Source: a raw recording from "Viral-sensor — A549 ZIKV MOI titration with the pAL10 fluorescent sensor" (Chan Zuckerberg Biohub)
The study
Live A549 human lung adenocarcinoma cells carrying the fluorescent Zika-virus sensor pAL10 were filmed on a Dragonfly confocal, in an uninfected well and in wells given Zika virus at MOI 0.2, 1 or 5, with 16 fields per condition. The collection is part of a viral-sensor timelapse effort.

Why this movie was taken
It is one field of the MOI 1 well (05), not chosen for what it shows. Left panel: sensor fluorescence (GFP), white. Right panel: label-free phase of the same field, one plane. From general knowledge, not the record, such sensors are anchored in the endoplasmic reticulum and move into the nucleus once the viral protease cuts them. There are 100 frames, 30 min apart, 0 to 49.5 h after the first frame; time since infection is not recorded. Scale 0.412 µm per pixel. Fluorescence is a projection that may miss part of the cells' depth, shown with gamma 0.7 and fixed contrast; the brightest parts can saturate. Bleaching, drift and focus are uncorrected. Fields of one well may overlap.

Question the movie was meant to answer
Do the sensor's brightness and location, and the cells' shape and number, change over time in a well given Zika virus at MOI 1, and if so when and in which cells?

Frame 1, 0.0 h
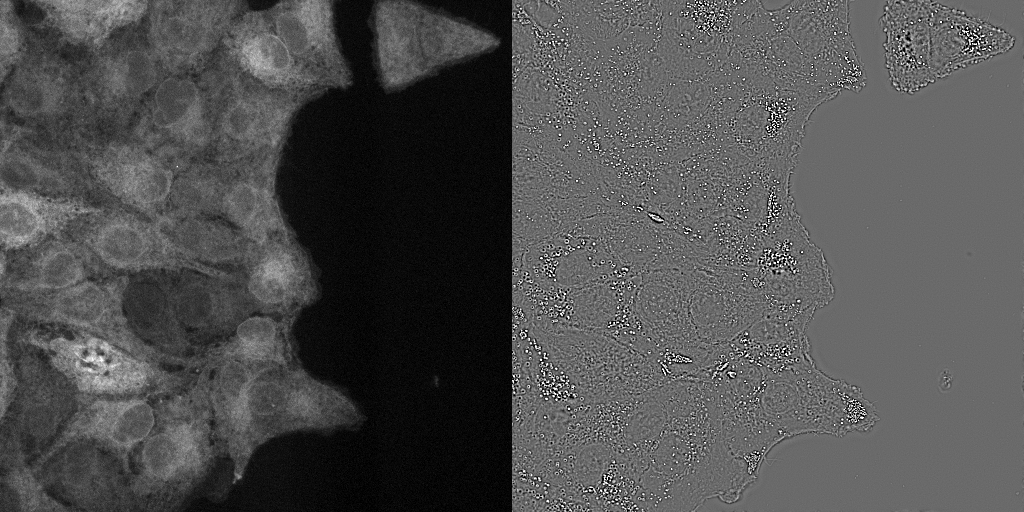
These A549 cells, lung epithelial cells that Zika virus can infect, form a joined sheet with a free edge, beside a small detached island that seems to hold two cells. Each carries pAL10, which should be tethered to the endoplasmic reticulum (ER). Zika replicates on ER membranes, where its NS2B-NS3 protease cuts the viral polyprotein. In sensors of this type, the same protease frees the fluorescent part to enter the nucleus, so nuclear filling would report active viral protein production, not merely virus entry.

At the start, the sensor looks uncut: it fills a fine cytoplasmic meshwork and rims many nuclei, as expected because the nuclear envelope is continuous with the ER, while nuclear interiors are no brighter than the surrounding cytoplasm. The grey within nuclei may come from ER above and below them in the projection. Expression varies widely between neighbours, so brightness alone cannot identify infection.

One bright, elongated cell in the sheet is probably entering mitosis. Its centre holds dark, blunt gaps about 2-3 µm long in intense ER signal, no rimmed nucleus is visible, and phase shows a mottled centre without a nuclear outline, as if condensed chromosomes exclude the sensor after the envelope breaks down. In another field of this well, a cell that took on this look was two daughter cells half an hour later. A single frame leaves vacuoles possible, but a sensor-filled nucleus should be a smooth, bright oval, and this is not. Phase otherwise shows flat, spread cells with clustered granules, probably vesicles or lipid droplets, and no widespread rounding. The sheet looks healthy, with open space to migrate into.

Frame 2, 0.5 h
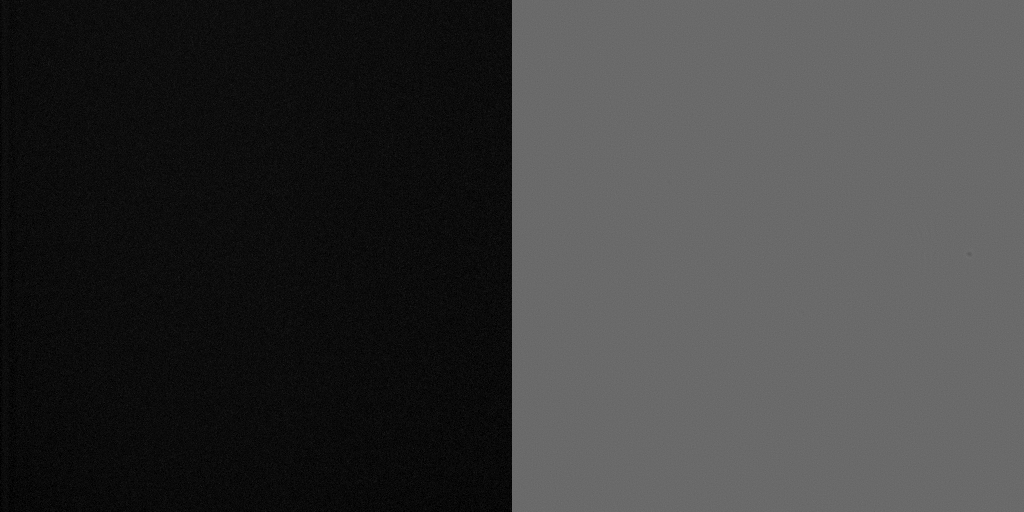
The cells cannot be read at this time point, and the loss of view is an imaging failure at this position rather than a response to Zika virus. The ER-pattern pAL10 signal and the phase outlines of every cell, including the detached island, vanish together within 30 minutes. Bleaching or sensor loss could darken the fluorescence but would leave cell borders and granules in phase. Virus-induced death is usually staggered from cell to cell and would be expected to leave rounded bodies or debris; none is visible. Four other fields of this same well still hold attached, spread cells at 0.5 h, so the well did not lose its cells. Peeling of this patch alone cannot be formally excluded, but a lost focal plane or a displaced stage is far more likely.

This interval therefore says nothing about protease activity, migration or survival here, and whether the probable mitotic cell divides is not seen.

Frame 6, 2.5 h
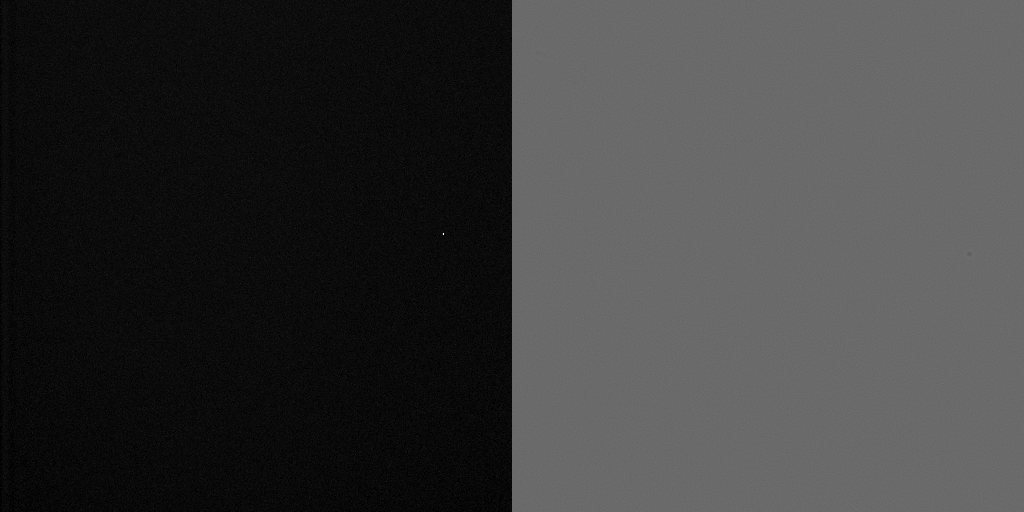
The A549 cells remain unreadable from 0.5 to 2.5 h: no ER-pattern pAL10 signal, nuclear signal, cell border or granule appears in any frame. Thin, curved streaks cross the phase plane at 2.0 and 2.5 h, in a different place each time and without sensor, so they are probably small particles drifting through liquid while the phase images were recorded, not cell edges. The single bright point at 2.5 h is far smaller than a nucleus, appears in only one frame and has no partner in phase. It is probably a detector event, not a sensor-filled nucleus or cell fragment.

Five consecutive blank time points make a brief glitch unlikely and point to a sustained loss of focus or position. They do not make virus killing more likely, since no rounded cell or late survivor is seen. Early protease cleavage, migration or division could be going on unseen, so this gap must not be counted as absence of infection or as cell loss.

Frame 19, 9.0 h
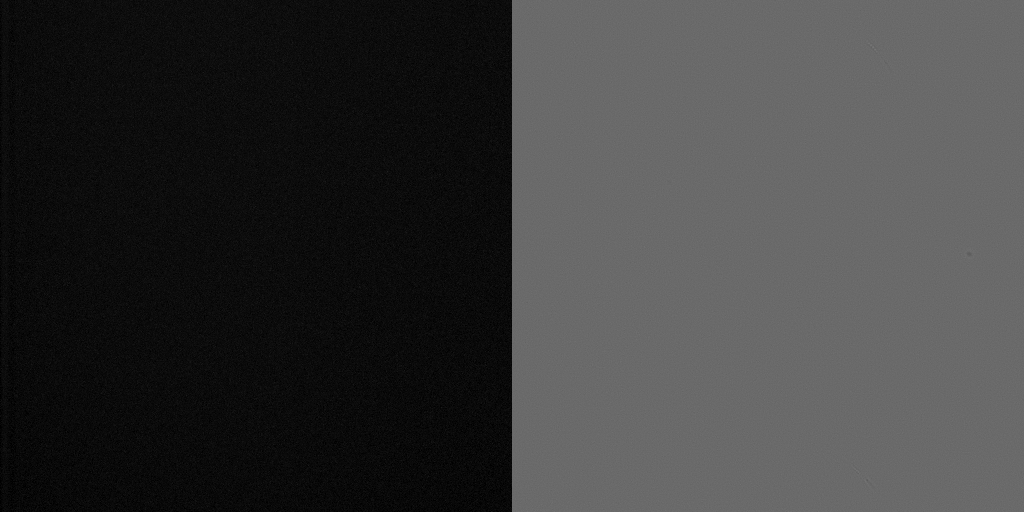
The A549 cells stay out of view from 2.5 to 9.0 h, so their response to Zika virus cannot be read: no pAL10 in ER or nuclei and no cell outline or granule appears at any time. The bright point at 2.5 h is gone by 3.0 h, which supports a detector event rather than a sensor-filled nucleus. A tiny dark speck in phase holds its place throughout, as it did at 0.0 h, and is probably dirt in the optics. Thin curved streaks at 3.5, 4.5 and 7.5 h each last one time point and have no cell body, so they are probably particles passing through liquid; they would fit a focal plane above the cells.

The hidden cells may not yet have cleaved much sensor. Other fields of this well still show ER-pattern sensor and no filled nuclei at 9.0 h. In another A549 line with a similar protease sensor, nuclear signal was first seen 8 to 9.5 h after Zika virus at a higher dose (PMC5850402), but the time since infection is not recorded here, so the two clocks cannot be aligned.

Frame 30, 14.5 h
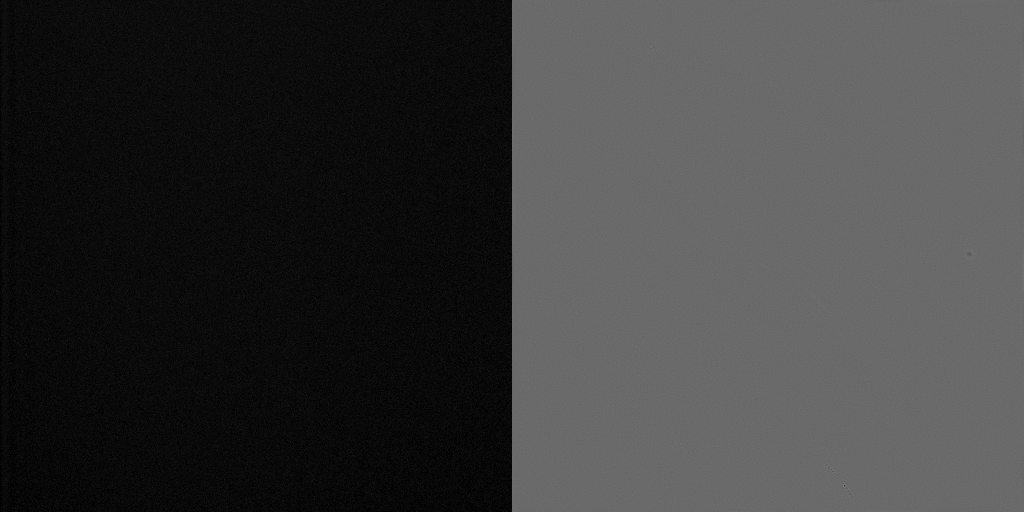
The A549 cells show no readable change from 9.0 to 14.5 h because none can be seen: no pAL10 signal in ER or nuclei, and no cell border or granule in phase. Two pinpoint signals at 13.5 h are much smaller than nuclei, have no partner in phase and are gone by 14.5 h, so they are probably detector events like the one at 2.5 h, not cleaved sensor in nuclei. Loose material does pass. Clear curved streaks cross the phase plane at 9.5, 10.5 and 14.0 h, and a row of evenly spaced dots lies beside broad, faint bands at 14.5 h. They share one slanted, curved course, so they probably trace small particles carried along while the phase images were recorded rather than fibres.

This field still cannot separate infected from uninfected cells, but cleavage was beginning elsewhere in the well: in three other fields the first nuclei fill with sensor between about 12 and 13.5 h. NS2B-NS3 protease is therefore probably accumulating in some cells of the hidden sheet too. These hours should be treated as missing data, not as zero cleavage or zero survival.

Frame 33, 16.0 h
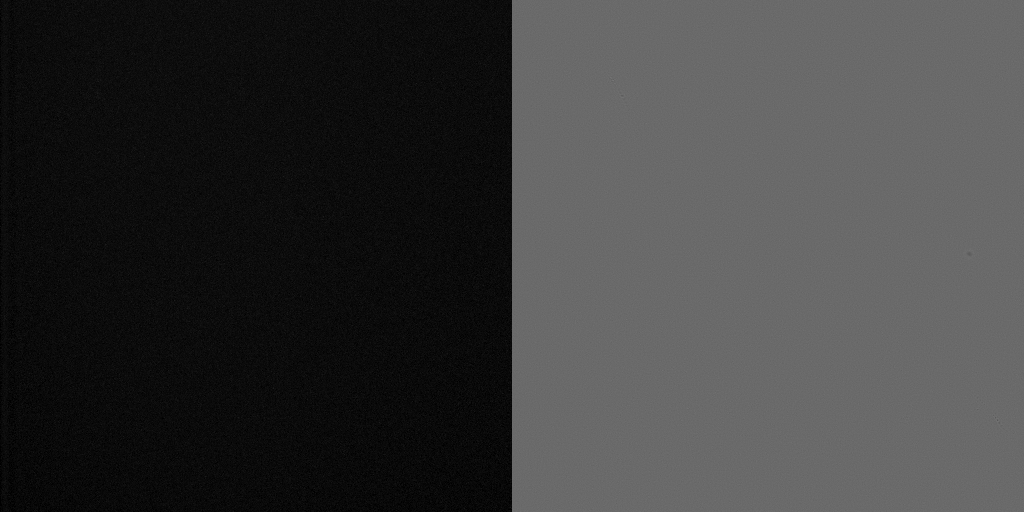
The A549 cells did not visibly change from 14.5 to 16.0 h, because none can be seen: all four time points lack pAL10 signal in ER or nuclei, and phase shows no cell border, granule or rounded body. Sensor fluorescence stays at the noise level. The dots and broad bands of 14.5 h are gone by 15.0 h and only a faint streak follows at 15.5 h, so they were passing material; the one fixed feature is the same tiny speck, probably dirt in the optics.

The interval therefore adds no evidence about NS2B-NS3 cleavage, division or death in this field. Whether any of its cells now has cleaved sensor in its nucleus remains unknown, although such nuclei are present in other fields of the well by this time. These hours should still be treated as missing data.

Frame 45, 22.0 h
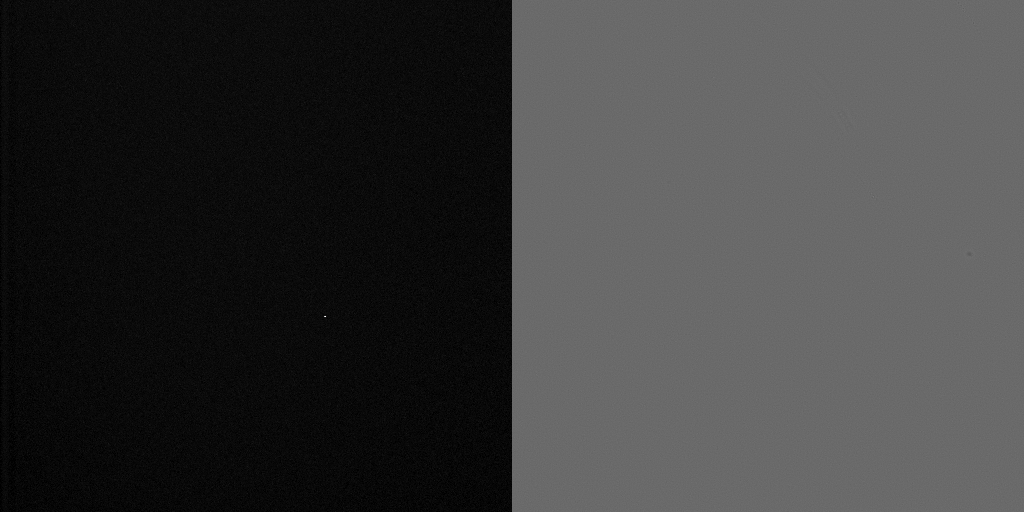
The A549 cells still cannot be read from 16.0 to 22.0 h: no time point shows pAL10 in ER or nuclei, and phase shows no cell border or granule. A small fluorescent object does pass at 17.5 h. It is elongated, only about 4 µm long, lies close to a faint phase streak and is gone by 18.0 h. It is much too small for a nucleus but larger than the single bright points, so it could be a drifting cell fragment carrying sensor or an autofluorescent particle. Curved phase streaks without sensor also cross at 16.5, 20.0, 21.5 and 22.0 h. The lone bright point at 22.0 h is unmatched in phase and is probably another detector event.

Over this span other fields of the same well gain many sensor-filled nuclei, while an uninfected field at the same times shows none, so the hidden sheet is probably passing through its main phase of NS2B-NS3 cleavage. That is an inference from other cells, and one fragment would not show virus-induced killing. The lack of cells here says little about survival, since floating cells could lie outside the imaged plane. These hours remain missing data.

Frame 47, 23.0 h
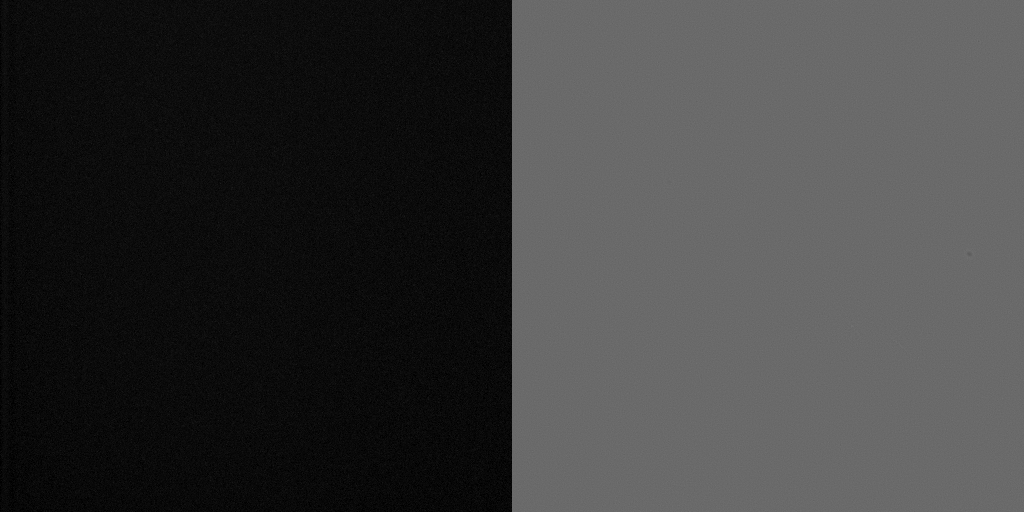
The A549 cells did not visibly change from 22.0 to 23.0 h, because none can be seen: pAL10 stays at noise level with no ER meshwork or filled nucleus, and phase shows no cell border, granule, rounded body or debris. The bright point at 22.0 h is gone by 22.5 h, as expected for a detector event and not for cleaved sensor, which should fill a whole nucleus and usually persist for hours. Faint streaks in phase at 22.5 h have no cell shape and are gone by 23.0 h, so they are not evidence of a returning cell.

This hour therefore adds nothing about NS2B-NS3 cleavage, division or death, and cannot separate a living sheet outside the view from a detached one. Infected cells may be making protease unseen, but that remains a guess, and the hour should be counted as missing data.

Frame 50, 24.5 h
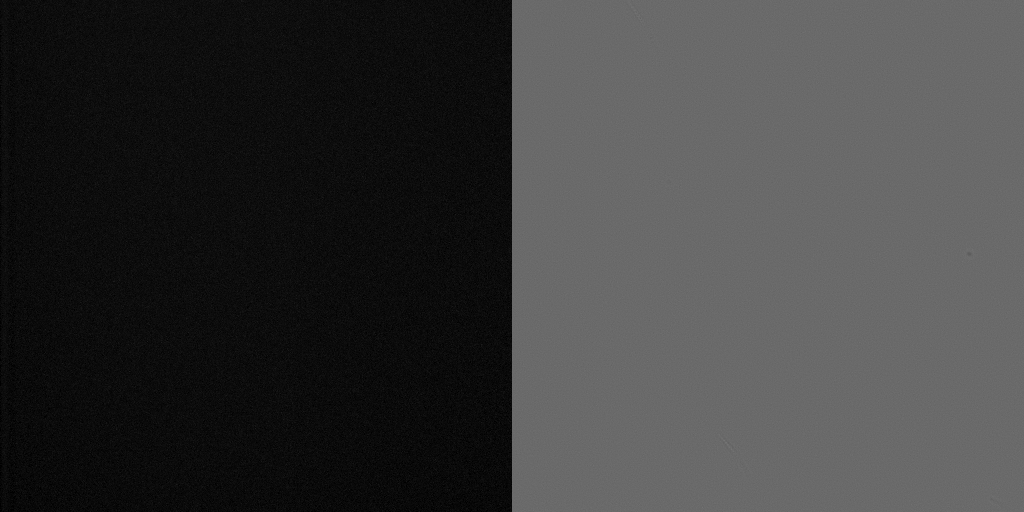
The A549 cells stay out of view from 23.0 to 24.5 h, with no pAL10 in ER or nuclei and no cell border in phase, so their response to Zika virus still cannot be read. At 23.5 h, however, a fluorescent hairpin of regularly repeated bars appears, and it is gone by 24.0 h. It resembles neither an ER meshwork nor a filled nucleus. The even repeats suggest one small object drifting while successive focal planes were recorded, so the projection probably drew its path rather than its shape. It could be a floating cell fragment carrying sensor, or an autofluorescent fibre or particle; no matching outline in phase identifies it.

If it was drifting, the imaged volume probably lies in liquid, and the faint, shifting phase streaks may likewise be moving material. That fits focus set above a living sheet, but also a detached one. One fragment would not show virus-induced killing, and cleavage remains unmeasured.

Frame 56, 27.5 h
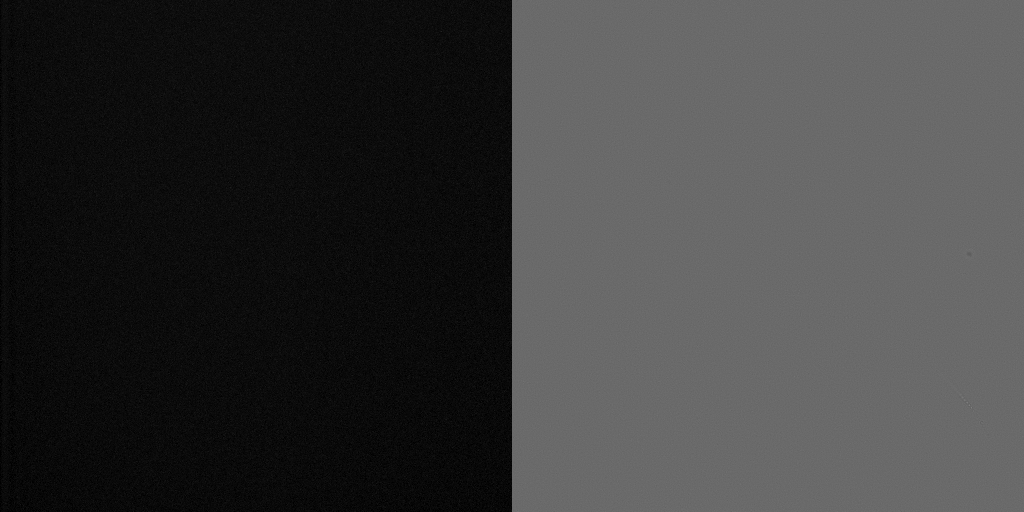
The A549 cells did not visibly change from 24.5 to 27.5 h, because none can be seen: pAL10 stays at noise level at all seven time points, with no ER meshwork or filled nucleus, and phase shows no cell border, granule, rounded body or debris. Nothing like the hairpin of 23.5 h returns, so that object was a single passing particle and not the start of a steady release of sensor-carrying fragments, although fragments outside the imaged volume would be missed. A faint phase streak at 27.5 h lies in a different place from the one at 24.5 h and has no cell shape; it could be material moving in the liquid, but it is too weak to identify.

Infected cells may be cleaving sensor or starting to die out of view, but this is a guess. These three hours remain missing data for cleavage, cell number and survival.

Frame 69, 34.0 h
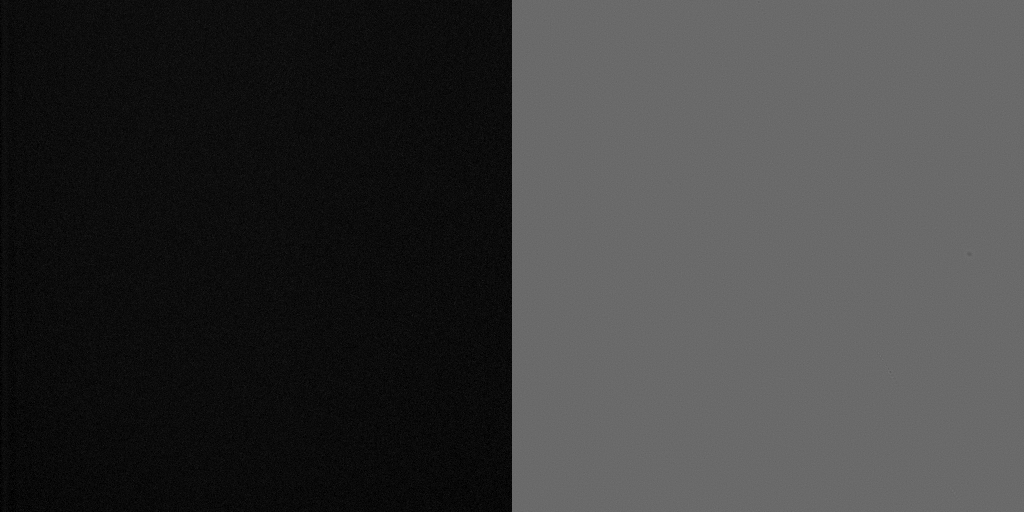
The A549 cells did not visibly change from 27.5 to 34.0 h, because none can be seen: pAL10 stays at noise level apart from one block of four saturated points at 29.0 h, probably a detector event, and no ER meshwork, filled nucleus, cell border or granule appears. Loose material does pass. At 30.0 h a strong streak and a row of dots cross the phase plane, and a faint, out-of-focus ringed body some 40 µm across lies nearby; a similar body in another place is still there at 30.5 h and gone by 31.0 h. It could be a floating rounded cell or a defocused particle, and it shows no sensor, so it cannot be called a dying infected cell. A broad curved streak follows at 33.5 h.

In another A549 line with a similar sensor, more than half of infected cells died within 16 h of nuclear filling, while uninfected neighbours mostly survived (PMC5850402). Hidden cells here could be in that phase, with progeny virus infecting neighbours, but this is a guess. These 6.5 hours remain missing data for cleavage, spread and cell number.

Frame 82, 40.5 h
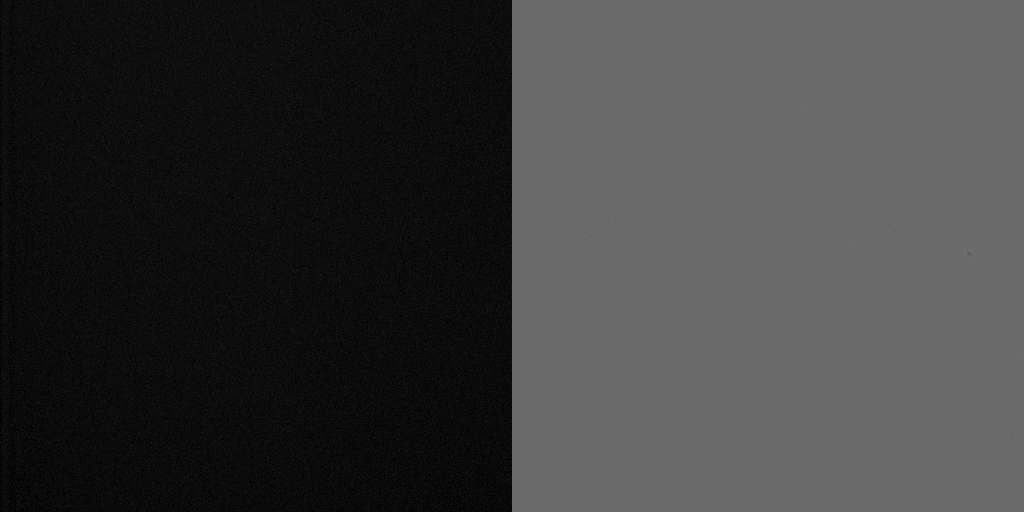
The A549 cells stay out of view from 34.0 to 40.5 h, with no ER meshwork, sensor-filled nucleus or cell border at any time. A long, gently curved streak about 55 µm long crosses the phase plane at 39.5 h and is gone by 40.0 h. It has no cell body, nucleus or granules, so it is not a returning sheet edge. Its broken, three-part course has the same slant and curve as streaks at 14.0, 16.5 and 33.5 h, so it is probably the path of a small drifting particle, drawn out while the phase images were recorded, rather than a fibre. A trace of fluorescence, barely above noise, lies on its sharpest part; that could be autofluorescence or a little sensor in cell debris. Shorter streaks, one broken into dots, appear at 35.0, 36.0 and 38.5 h and fit the same explanation.

The streaks show that phase still forms contrast, so the blank view is not a dead light path. The imaged plane probably sits in liquid, above the sheet unless this patch has come loose. Cleavage, viral spread and survival remain unmeasured here.

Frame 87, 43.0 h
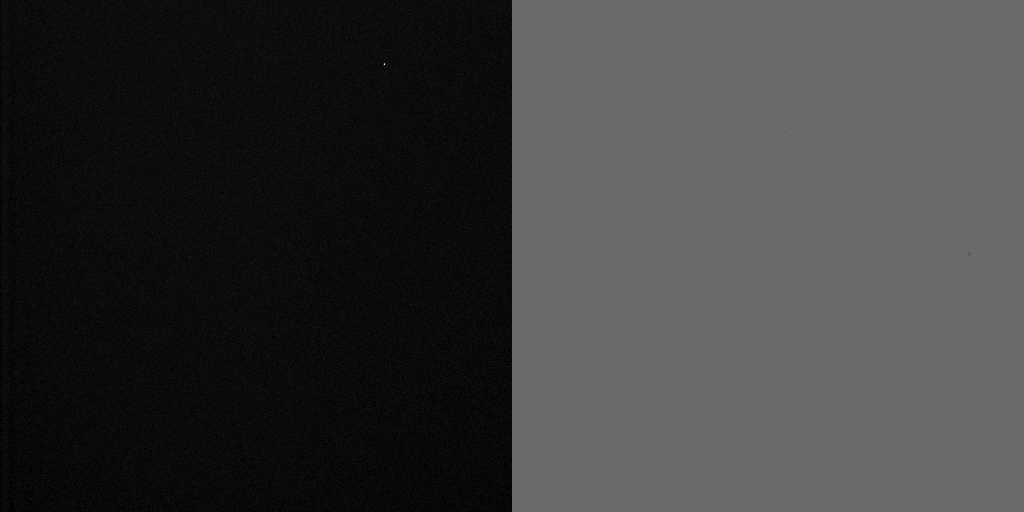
The A549 cells stay out of view from 40.5 to 43.0 h, with no pAL10 in ER or nuclei and no cell border, granule or rounded body in phase. A streaked object crosses the phase plane at 42.5 h and is gone by 43.0 h. It follows the same slanted, curved course as the streak at 39.5 h but in another place, with a row of dots nearby, so it is probably drifting particles drawn out during imaging rather than a fibre. It carries no visible sensor, which gives no support to a fragment of a sensor-bright cell. A dead cell could have leaked its sensor, however, and the object may have moved between the two exposures. Fainter traces at 41.0 and 42.0 h fit the same kind of particle.

The lone bright point at 43.0 h is far smaller than a nucleus and unmatched in phase, so it is probably another detector event.

Similar streaks have crossed since the first hours of the movie, so these do not mark the start of virus-induced shedding. Cleavage, spread and survival remain unmeasured.

